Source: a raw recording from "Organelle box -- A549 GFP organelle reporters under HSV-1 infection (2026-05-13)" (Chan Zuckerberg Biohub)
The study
Live A549 human lung adenocarcinoma cells, each well carrying one of eight GFP-tagged organelle markers, were left uninfected or infected with mCherry-tagged herpes simplex virus 1 (HSV-1) at MOI 3 and imaged by spinning-disk confocal every 3 h. The collection allows organelles to be compared with and without infection.

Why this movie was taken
It is one of 8 uninfected control fields (well D2) for the MAP4 marker; 16 infected fields come from well C2. Fields of one well may overlap and are not independent replicates. Top left: GFP-tagged MAP4 (microtubules), a maximum projection that may not span the cells' whole depth. Top right: label-free phase reconstructed from brightfield, one plane. Bottom left: virus mCherry channel, one plane; no virus was added to this well. Bottom right: Hoechst (DNA), one plane. Eight frames at 0, 3, 6, 9, 12, 15, 18 and 21 h after virus was added to the infected wells; 0.352 µm per pixel. Cells can move, divide or detach unseen between frames. Fluorescence is shown with gamma 0.7 and fixed contrast; the brightest parts can saturate. No correction for bleaching, drift or focus.

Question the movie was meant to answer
Without virus, what happens over 21 h to the microtubule marker, the cells' shape and number, and their nuclei?

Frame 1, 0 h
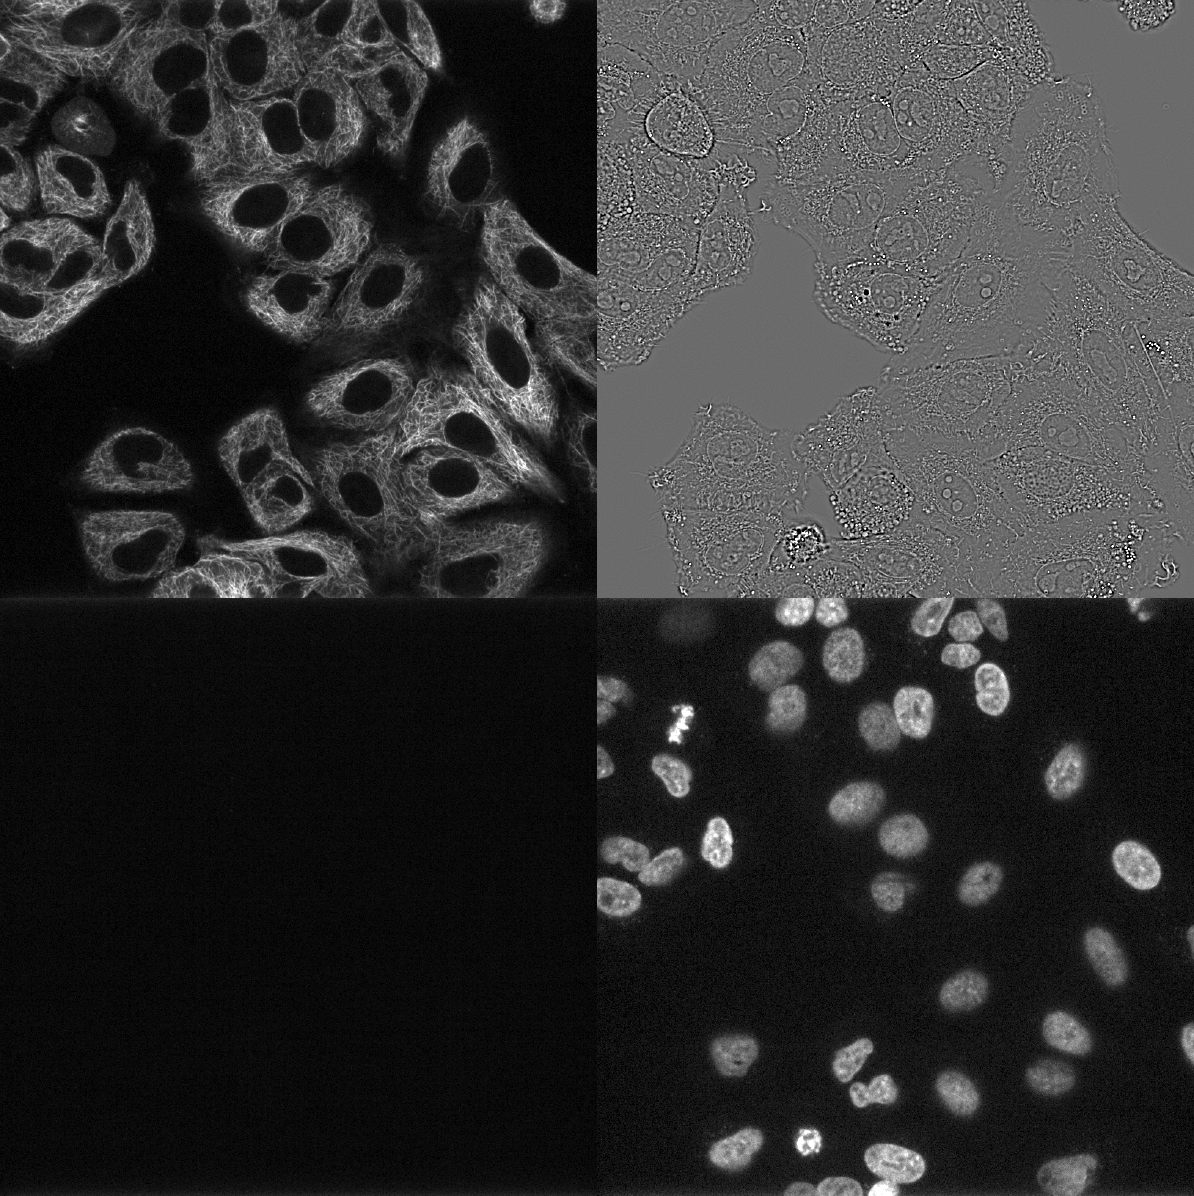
These are A549 lung adenocarcinoma cells, an epithelial line that grows as spread, adherent islands. MAP4 binds along microtubules and, from other work, helps stabilise them, so its GFP tag reports the tracks that position organelles and carry cargo, and that rebuild as a spindle at division. Incoming HSV-1 capsids are known to use these tracks to reach the nucleus. This uninfected well sets the baseline for that comparison: how the network, cell shape, number and nuclei change through growth and imaging alone.

At the start, the culture is subconfluent and growing. Most cells are flat and in interphase, with a dense MAP4 mesh that wraps the nucleus, is excluded from it, and runs lengthwise in elongated cells. Their Hoechst-stained nuclei are mostly smooth ovals with nucleoli visible in phase; a few are indented or lobed, common in this tumour line. One cell in the upper-left island is in mitosis: it has rounded up, its chromosomes are condensed into an irregular plate, and MAP4 has left the mesh for a small bright focus, probably the spindle, over a diffuse pool. Near the lower edge, a small granular cell with compact, clumped DNA and no clear spindle is probably dying, though early mitosis is possible. The virus channel is empty, as expected.

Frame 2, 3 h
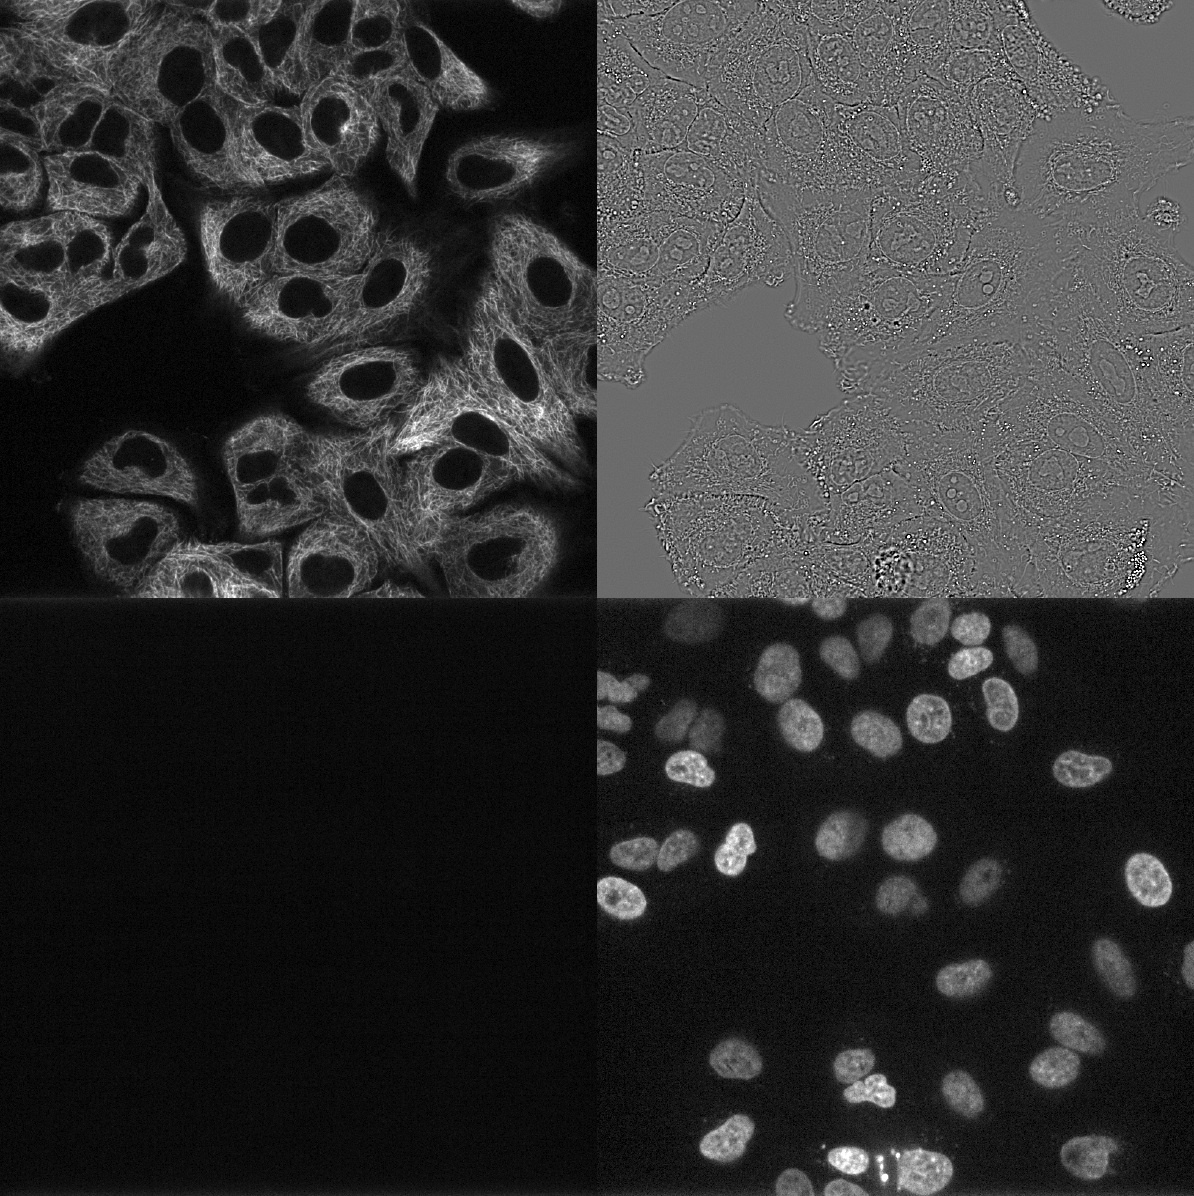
The culture keeps proliferating. The mitotic cell in the upper-left island has finished dividing: its condensed plate is replaced by two adjacent nuclei with dim, decondensed Hoechst signal, and MAP4 has returned to a mesh around each as the cells spread. Segregation, cytokinesis and microtubule rebuilding therefore all fitted within 3 h. A second division probably went unseen in the upper island, where two nuclei of about 60% the area and under half the Hoechst signal lie where one larger one was. No cell is caught in metaphase or anaphase in this frame.

In the same island, a cell with a round nucleus has gathered MAP4 into a bright spot beside it, probably microtubules concentrating at the centrosome, perhaps ahead of mitosis. Near the lower edge, DNA is now in small bright fragments beneath a vacuolated, granular body, which suggests apoptosis, though whether this is the clumped cell seen earlier is unclear.

Elsewhere the interphase mesh persists. Cells at the central gap have spread into it, and bare substrate falls from about 17% to 11% of the field. A cell at the right, whose MAP4 mesh stands alone although its thin lamella already touches its neighbours, has elongated and turned, consistent with migration. The virus channel remains empty.

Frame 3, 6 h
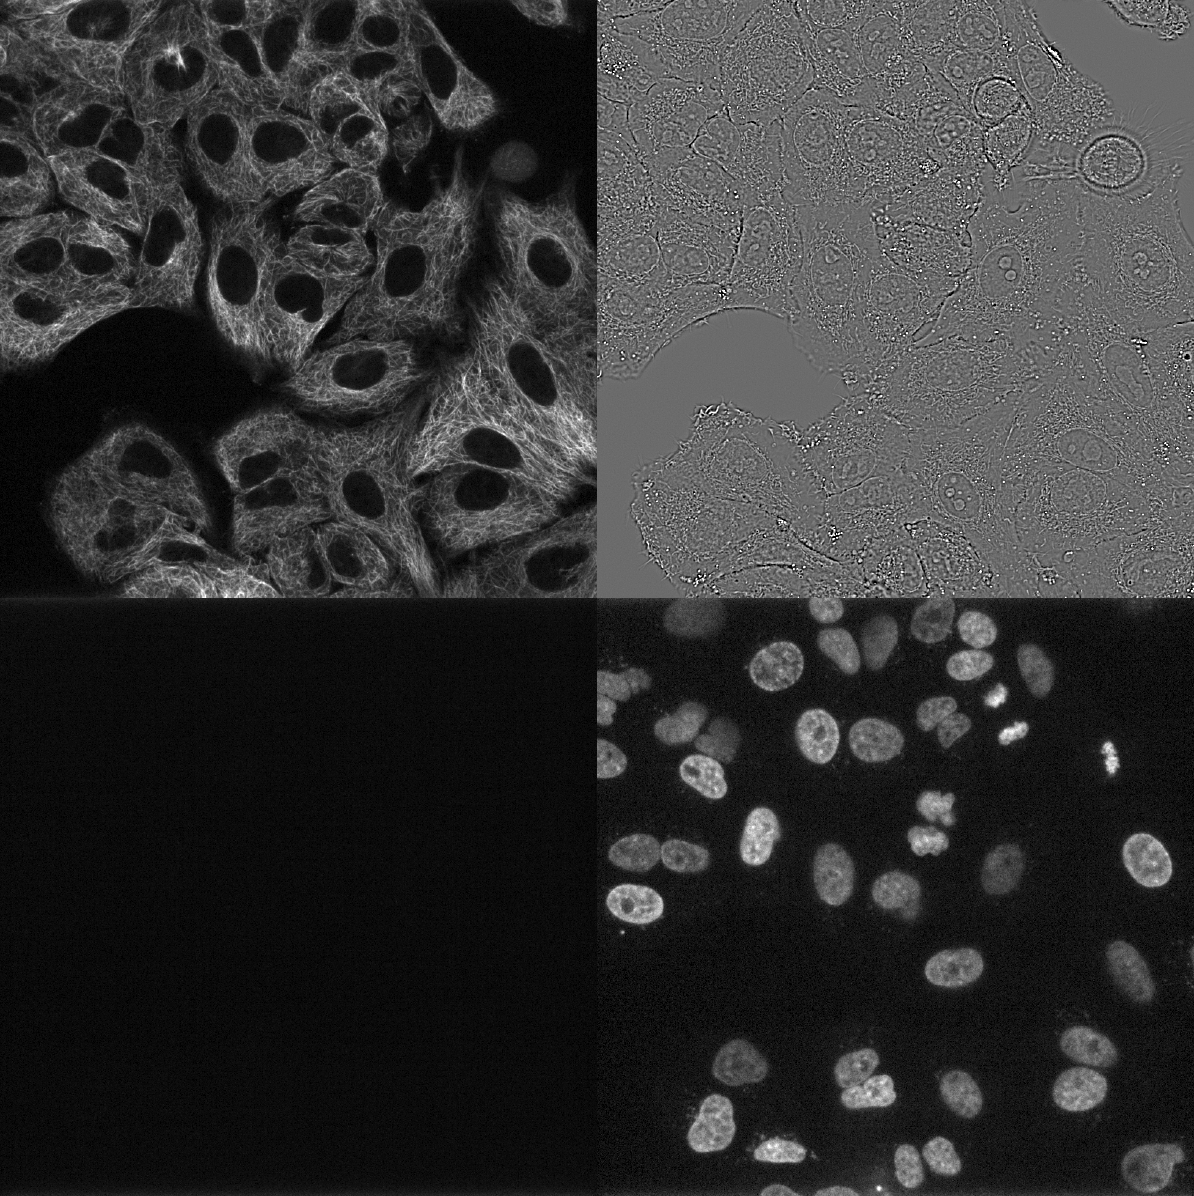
The culture has entered a burst of division, with cells caught at successive stages. In the upper island, the cell with the bright MAP4 spot has given way to two small neighbouring nuclei inside a rebuilt mesh, supporting the premitotic reading. Single nuclei in the central group and near the lower edge have also been replaced by pairs; the central pair is still lumpy, but microtubules already surround both, so the interphase array reforms before the nuclei fully smooth out.

At the island's right edge, two small round cells hold compact DNA, consistent with telophase, and filamentous MAP4 already surrounds it. The elongated right-hand cell has stopped crawling and rounded up in metaphase, its chromosomes in a plate and retraction fibres anchoring it; its MAP4 looks dim and diffuse, perhaps partly because it stands above the imaged depth. Another upper cell now has a MAP4 aster beside a round, speckled nucleus and may divide next.

The granular body near the lower edge has shifted to the very border of the field, with one bright DNA fragment still in view, so the dead material has mostly drifted out of field or focus and has not been cleared. The virus channel remains empty.

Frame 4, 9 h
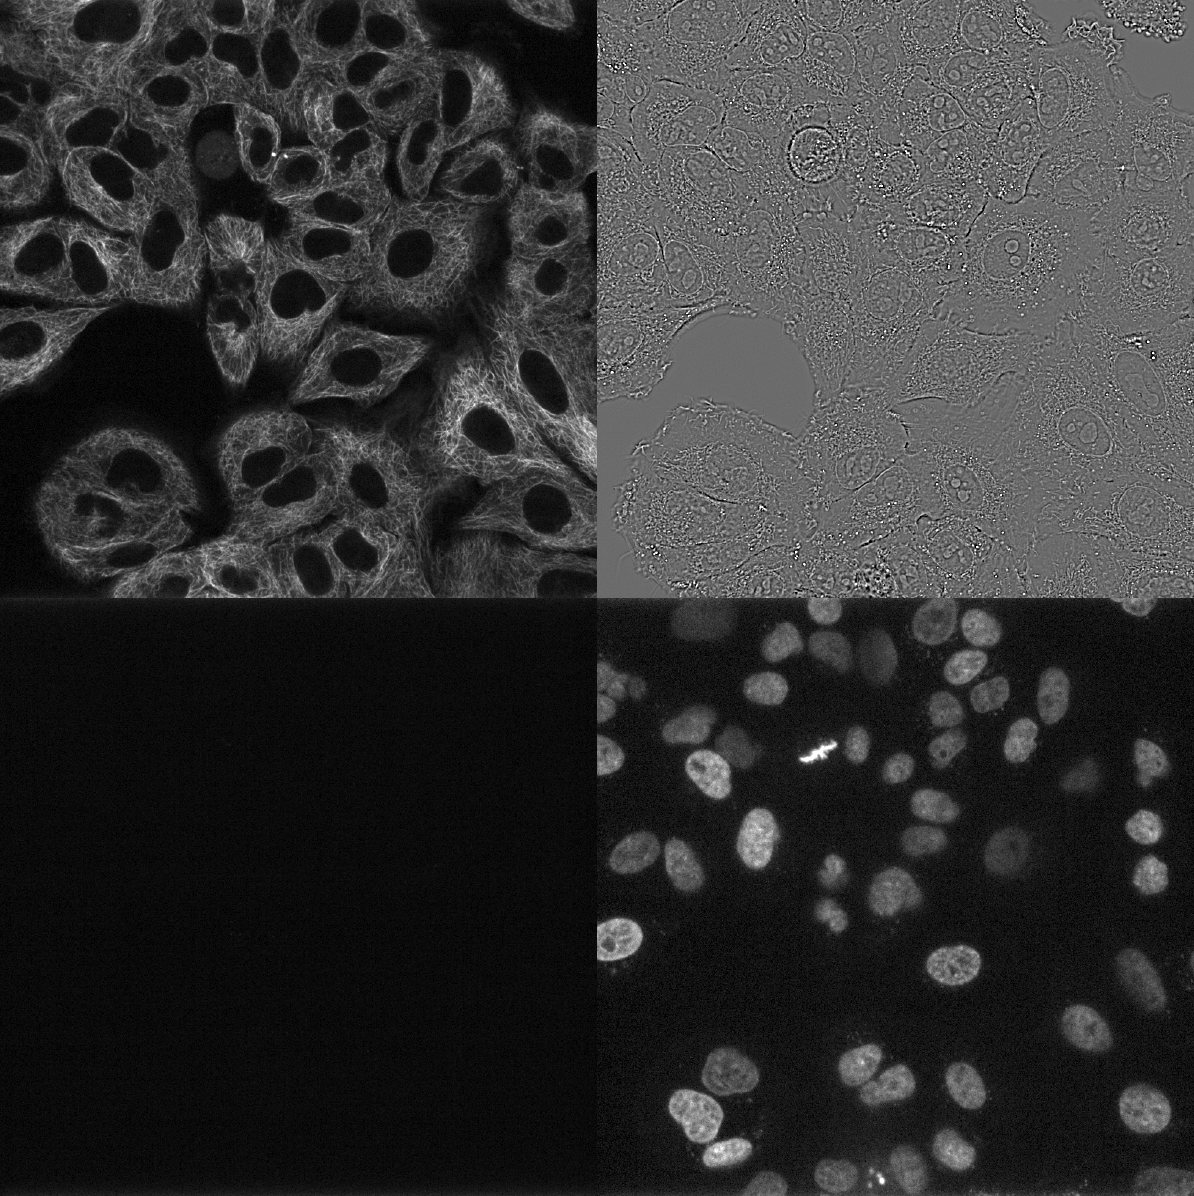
The division burst continues, and cells caught earlier are completing it. The upper aster-bearing cell has been replaced by two small nuclei, as predicted. The right-hand metaphase cell has become two spread cells, still joined by a tiny pair of MAP4 spots at a bridge visible in phase, probably a midbody. One daughter nucleus has a tail that fills its own small hole in the MAP4 mesh, perhaps a micronucleus from a lagging chromosome, though no lagging was seen. The lumpy central pair now has smooth nuclei, so nuclear reshaping finished within 3 h.

Of two neighbours in the upper island, one has rounded up in metaphase. The other is now two small cells with bright MAP4 spots between them, probably midbody microtubules awaiting abscission. The metaphase cell's MAP4 is again dim and diffuse. Depth may contribute, as may mitotic phosphorylation: in other work phosphorylation detaches MAP4 from microtubules [PMC6743305], and Cdk1 is reported to reduce its stabilising ability [PMC5778756]. Beside the gap, an elongated cell has given two lobed nuclei with microtubules fanning toward its ends, consistent with very recent exit from mitosis. A nucleus at the right has also become a pair.

DNA fragments again lie beneath the granular body at the lower edge, probably the same remains back in view. The virus channel stays empty.

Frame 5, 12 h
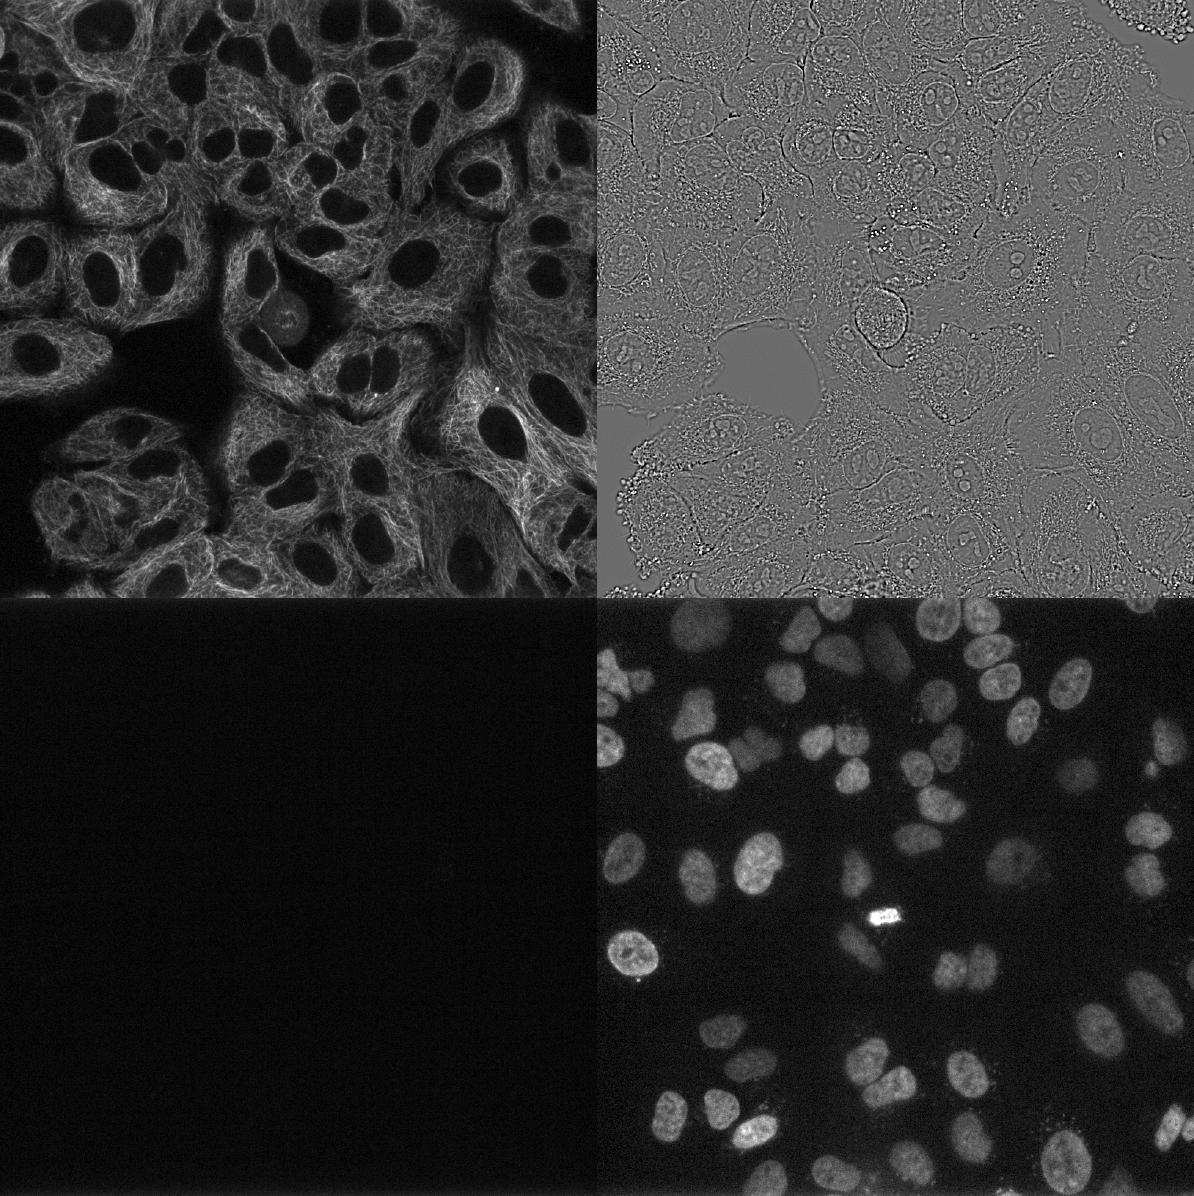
Proliferation continues, with divisions at several sites and new cells filling space. The upper island's metaphase cell is now two adjacent daughters with smooth nuclei and a meshwork of MAP4. The pair beside it has lost its bright midbody spots, probably through abscission. At the gap, the elongated dividing cell's lobed nuclei have become smooth ovals in two spread cells, supporting recent mitotic exit. Its neighbour has rounded into metaphase, with a compact DNA plate and a faint MAP4 spindle-like focus within a diffuse pool. The spindle-shaped cell below now has two nuclei, the lower-left cluster has gone from three nuclei to five, implying two divisions, and a large lower-right nucleus has probably become the pair now at the field edge.

Not every nucleus looks normal. One dim upper nucleus, a daughter of the 0 h mitosis, is now several lobes. It was a smooth oval at 3 h and indented at 6 and 9 h, and its total Hoechst signal has barely changed since 6 h, so it probably reshaped during interphase; a segregation error in the earlier division is not excluded. At the right, the daughter nucleus that had a tail now has a separate small DNA body beside it, probably a micronucleus. Its appearance so soon after the 6-9 h division fits a chromosome left behind.

Cell spreading has narrowed the gap. The lower-edge DNA fragments are gone again. The virus channel stays empty.

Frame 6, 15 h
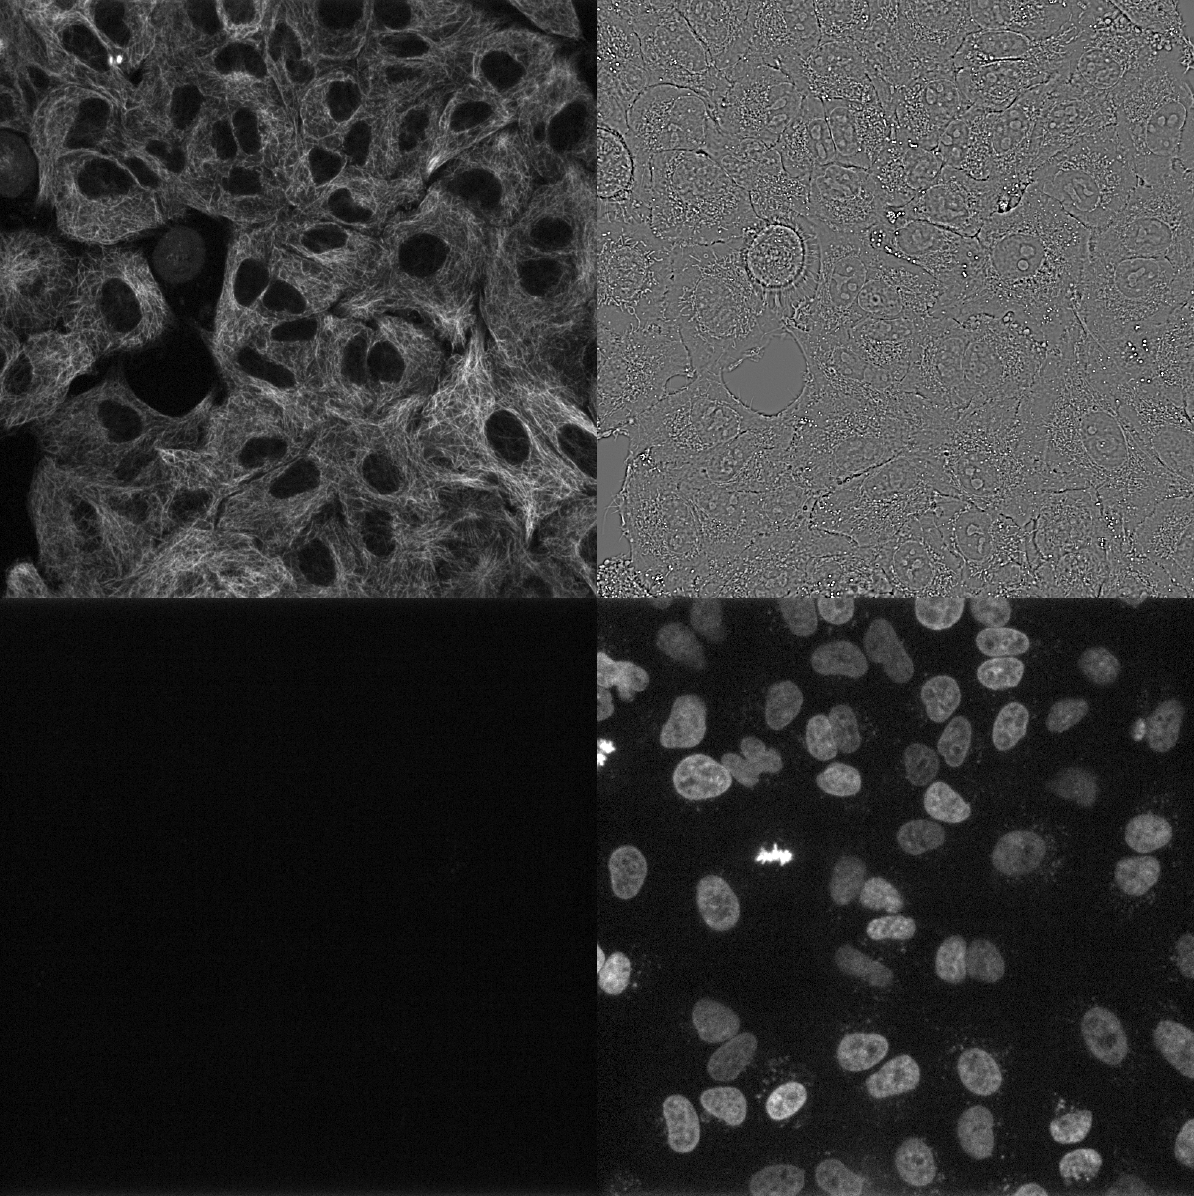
The culture is still dividing and is closing its remaining gaps. The metaphase cell at the gap has become two small nuclei inside a rebuilt MAP4 mesh. The cell across the gap, whose nucleus was large and bright (probably replicated DNA), has rounded into metaphase with retraction fibres still attached. A cell at the left edge, also bright earlier, holds condensed chromosomes. MAP4 is dim and diffuse in both, as in previous metaphases.

About four more divisions finished unseen. At upper left, one large nucleus is now a pair, with paired bright MAP4 spots nearby that are probably bundles flanking a midbody. At lower right, a large nucleus has become two lumpy ones, suggesting recent mitotic exit. At upper right, one nucleus has been replaced by two, each with about half its Hoechst signal. Lower on the left edge, a very large, bright nucleus is probably also a pair now, one of them cut by the field edge.

Cells have spread from several sides, shrinking the central gap and merging the lower-left cluster with its neighbours; bare substrate is now under 1% of the field. MAP4 filaments now veil more nuclei, perhaps from flattening, overlap or focus. The multilobed nucleus and probable micronucleus persist, so these are lasting abnormalities. The virus channel stays empty.

